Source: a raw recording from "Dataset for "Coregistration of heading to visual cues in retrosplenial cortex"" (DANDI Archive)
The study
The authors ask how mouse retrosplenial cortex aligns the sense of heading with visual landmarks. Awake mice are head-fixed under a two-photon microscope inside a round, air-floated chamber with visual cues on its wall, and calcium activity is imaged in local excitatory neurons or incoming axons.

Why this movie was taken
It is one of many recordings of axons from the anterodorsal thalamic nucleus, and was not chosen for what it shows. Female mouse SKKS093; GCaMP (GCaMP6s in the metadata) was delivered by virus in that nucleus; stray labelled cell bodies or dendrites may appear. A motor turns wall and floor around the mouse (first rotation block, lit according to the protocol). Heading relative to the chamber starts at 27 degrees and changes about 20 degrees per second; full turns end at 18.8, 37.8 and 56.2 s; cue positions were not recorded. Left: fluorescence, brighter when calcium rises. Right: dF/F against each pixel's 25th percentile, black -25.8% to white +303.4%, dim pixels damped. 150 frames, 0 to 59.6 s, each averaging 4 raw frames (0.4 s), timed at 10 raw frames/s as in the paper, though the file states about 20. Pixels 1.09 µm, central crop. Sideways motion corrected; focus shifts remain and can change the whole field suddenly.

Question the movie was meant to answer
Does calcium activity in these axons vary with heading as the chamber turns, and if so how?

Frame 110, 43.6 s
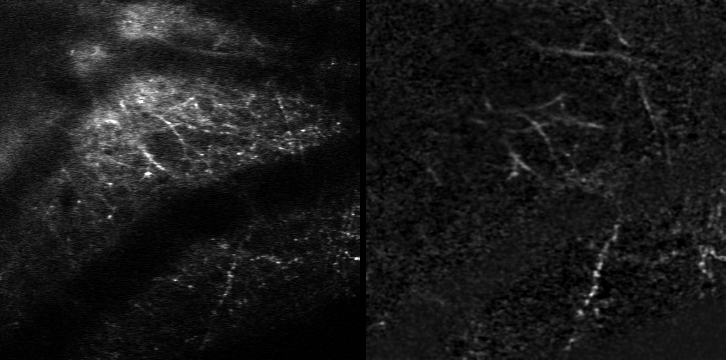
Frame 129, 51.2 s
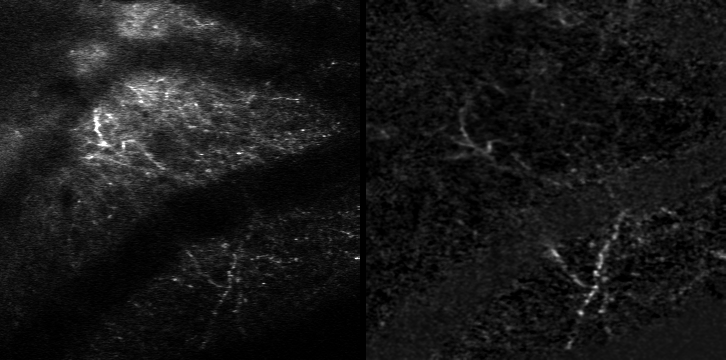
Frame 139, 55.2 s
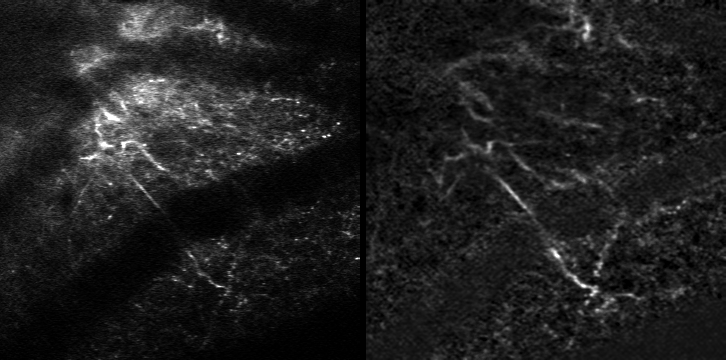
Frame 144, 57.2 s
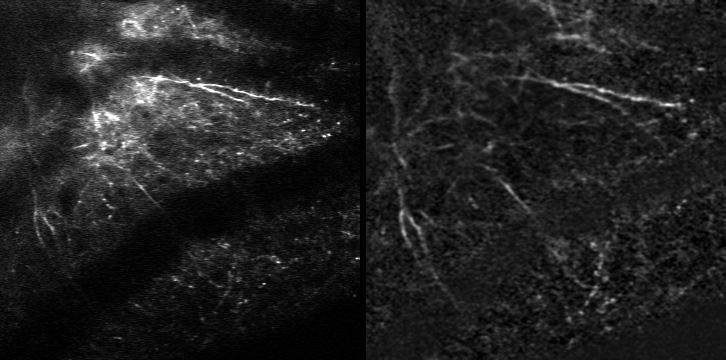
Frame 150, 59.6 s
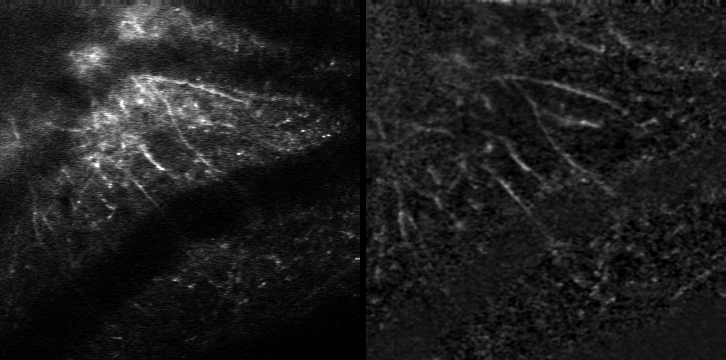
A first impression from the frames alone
The far end of the hub-to-chain process lights before its hub end, against the order given in note 16. Seen: at 51.2 s a short bright segment beyond the vessel lies on the same course as the brightest part of the oblique process at 54.4 s, while the stretch nearer the hub is not yet evident. At 52.4 s the hub-side stretch is lit and the far segment is weaker; by 54.4 s the whole course is bright. Inference: a local distal event may precede a branch-wide one, as distal dendritic input or a local spike could produce, instead of simple spread from hub to chain.

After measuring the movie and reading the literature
Two separately active stretches mistaken for one fibre
The far stretch of what looks like one nerve fibre does light 1.2 s before the near stretch, but the two switched on together in none of 12 events, so they are most simply two fibres that line up across a blood vessel; nobody has traced them.

Fibres labelled from the anterodorsal thalamus cross a large vessel in this field of retrosplenial cortex. The first reader saw an oblique process light at its far end before its hub end and suggested a local distal event.

First, the missing test: no depth stack exists, so the two stretches cannot be traced. What follows shows independent activity; separate fibres are inferred.

The order is real, once. At 51.2 s the far segment rises about ten baseline SDs while the hub-side stretch stays near baseline until 52.4 s. The far segment follows the same course, within a pixel, at its second rise at 53.2 s. Image shifts are at most 0.3 px.

The assumption of one process does not hold up. The two stretches stepped together in 0 of 12 events: 9 of 9 hub-side events, across this movie and another of the same field (rec_16005692), left the far segment without a step, and 3 of 3 far events came without a hub-side step in that frame. In rec_16005692 the vessel stretch on the hub-side line does rise on average with hub-side events, while the far segment does not. A small fork on the hub side brightened in the same frame as the far segment in 3 of 3 events. If fork and far segment are one neurite, its two sides light within one frame and no distal-first order remains.

Evidence against this reading: hub-side changes precede far changes by two frames with r = 0.49, from one late overlap. The hub proper, unlike the fork, brightens mostly one frame after the far segment. The 24.8 s far event matches the later ones only at r = 0.50 and may be a neighbouring fibre, leaving two secure events. The fork link has no support outside those events. Silence of the far segment in rec_16005692 could partly reflect focus. How often fibres line up by chance is unmeasured, since my detector missed this very pair.

Could processing have produced it? Averaging four frames cannot create a three-frame delay, but it can hide a fork-to-segment lag under 0.4 s. If the file's 20 frames/s is right, all times halve. The clip is 600 of 7550 raw frames, so shared events elsewhere cannot be excluded. Rigid motion correction leaves focus changes.

The nearest paper opened, PMC12121936, already treats assigning segments to neurons as a known difficulty and solves it by zero-lag correlation. Neighbouring thalamic boutons with different tuning are also known. Nothing beyond this one example is new. The claim covers these two segments in one mouse only.

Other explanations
1. One dendrite, local distal event then branch-wide event (first reader). For: near-collinear course; F 3 frames before H once; H two frames before F's second rise (lag r 0.49). Against: 0 of 12 events shared in the same frame; 9 of 9 H events leave F without a step; a hub-side fork accompanies F in 3 of 3. It needs compartments that are independent in both directions. About 6%.

2. One axon with local calcium or branch failure. For: bouton-specific events on one axon are reported (PMC12488484). Against: as rival 1, and most of the ~60 um F segment is involved rather than single boutons. About 5%.

3. Several fibres bundled on F's own course, so its events come from different cells. For: the 63 event is r 0.50-0.54 with the others, off by up to 6 px in one row, and adds another branch. The tile near the chain behaves differently at 129 and 134. Against: 129 and 134 maps r = 0.81, and the fork steps with all 3. This is a variant of the best explanation, roughly 30% within it.

4. Focus shift, drift or field artefact. Against: shifts at most 0.3 px, opposite-sign steps in neighbouring structures, no field-wide jump. About 2%.

5. Early H hidden by vessel shadow or display. Against: measured on the fluorescence panel, where H reaches z above 17 three frames later. Not excluded: a very small early H (z 2.9 at frame 130). About 2%.

The rest (about 5%) is unassigned.

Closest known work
Nearest: PMC12121936 (opened, passages). It says segments of one neuron appear as disconnected regions, that deciding which belong together is difficult, and groups them by zero-lag correlation. Same logic here; hippocampal axons there. Left as new: only this example in thalamic fibres of retrosplenial cortex, which is not a new principle.

PMC10082791 (opened, passages): same data; separately tuned ADN axons; no event order along fibres.

PMC5614559 (opened, passages): neighbouring thalamocortical boutons in auditory cortex differ widely in tuning. Same principle; different area, stimulus, anaesthetised mice in the passage read.

PMC12488484 (opened, passages): boutons on one corticostriatal axon show unique events. Precedent for rival 2; bouton scale, not a whole segment.

PMC6664352 (opened, passages): apparent branch-specific dendritic signals can mislead when the trunk is unseen.

PMC9640570 (search abstract only, not opened): local dendritic spikes in PV interneurons spreading from hot spots; what rival 1 would resemble.

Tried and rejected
Base rate of end-to-end collinear segments starting in different frames, 5 movies: the detector missed the F/H pair itself, so its counts (7 different-onset and 23 same-frame pairs) are not used. How often unrelated fibres line up is therefore unmeasured.

Whole unmasked tiles stepping above z 4 at both 63 and 129: 1 of 396; the fork shows clearly only with tiles masked on the 134 step, which are independent of 63 and 129 but not of 134. Of 37 such tiles, 6 exceed z 4 at both: 4 near the fork, 2 on F.

Hub itself (x 95-112, y 125-150): +18 at 129 but +70 at 130, so most of the hub does lag F by one frame, together with the upper process; only the fork is simultaneous with F.

Heading: F's onsets are at 140, 292 and 331 degrees; earlier passes give no comparable event. No heading tuning is claimed.

Raw unaveraged frames and later blocks not available, so the suggested raw kymograph was not made. A check failed on import; a check did nothing.

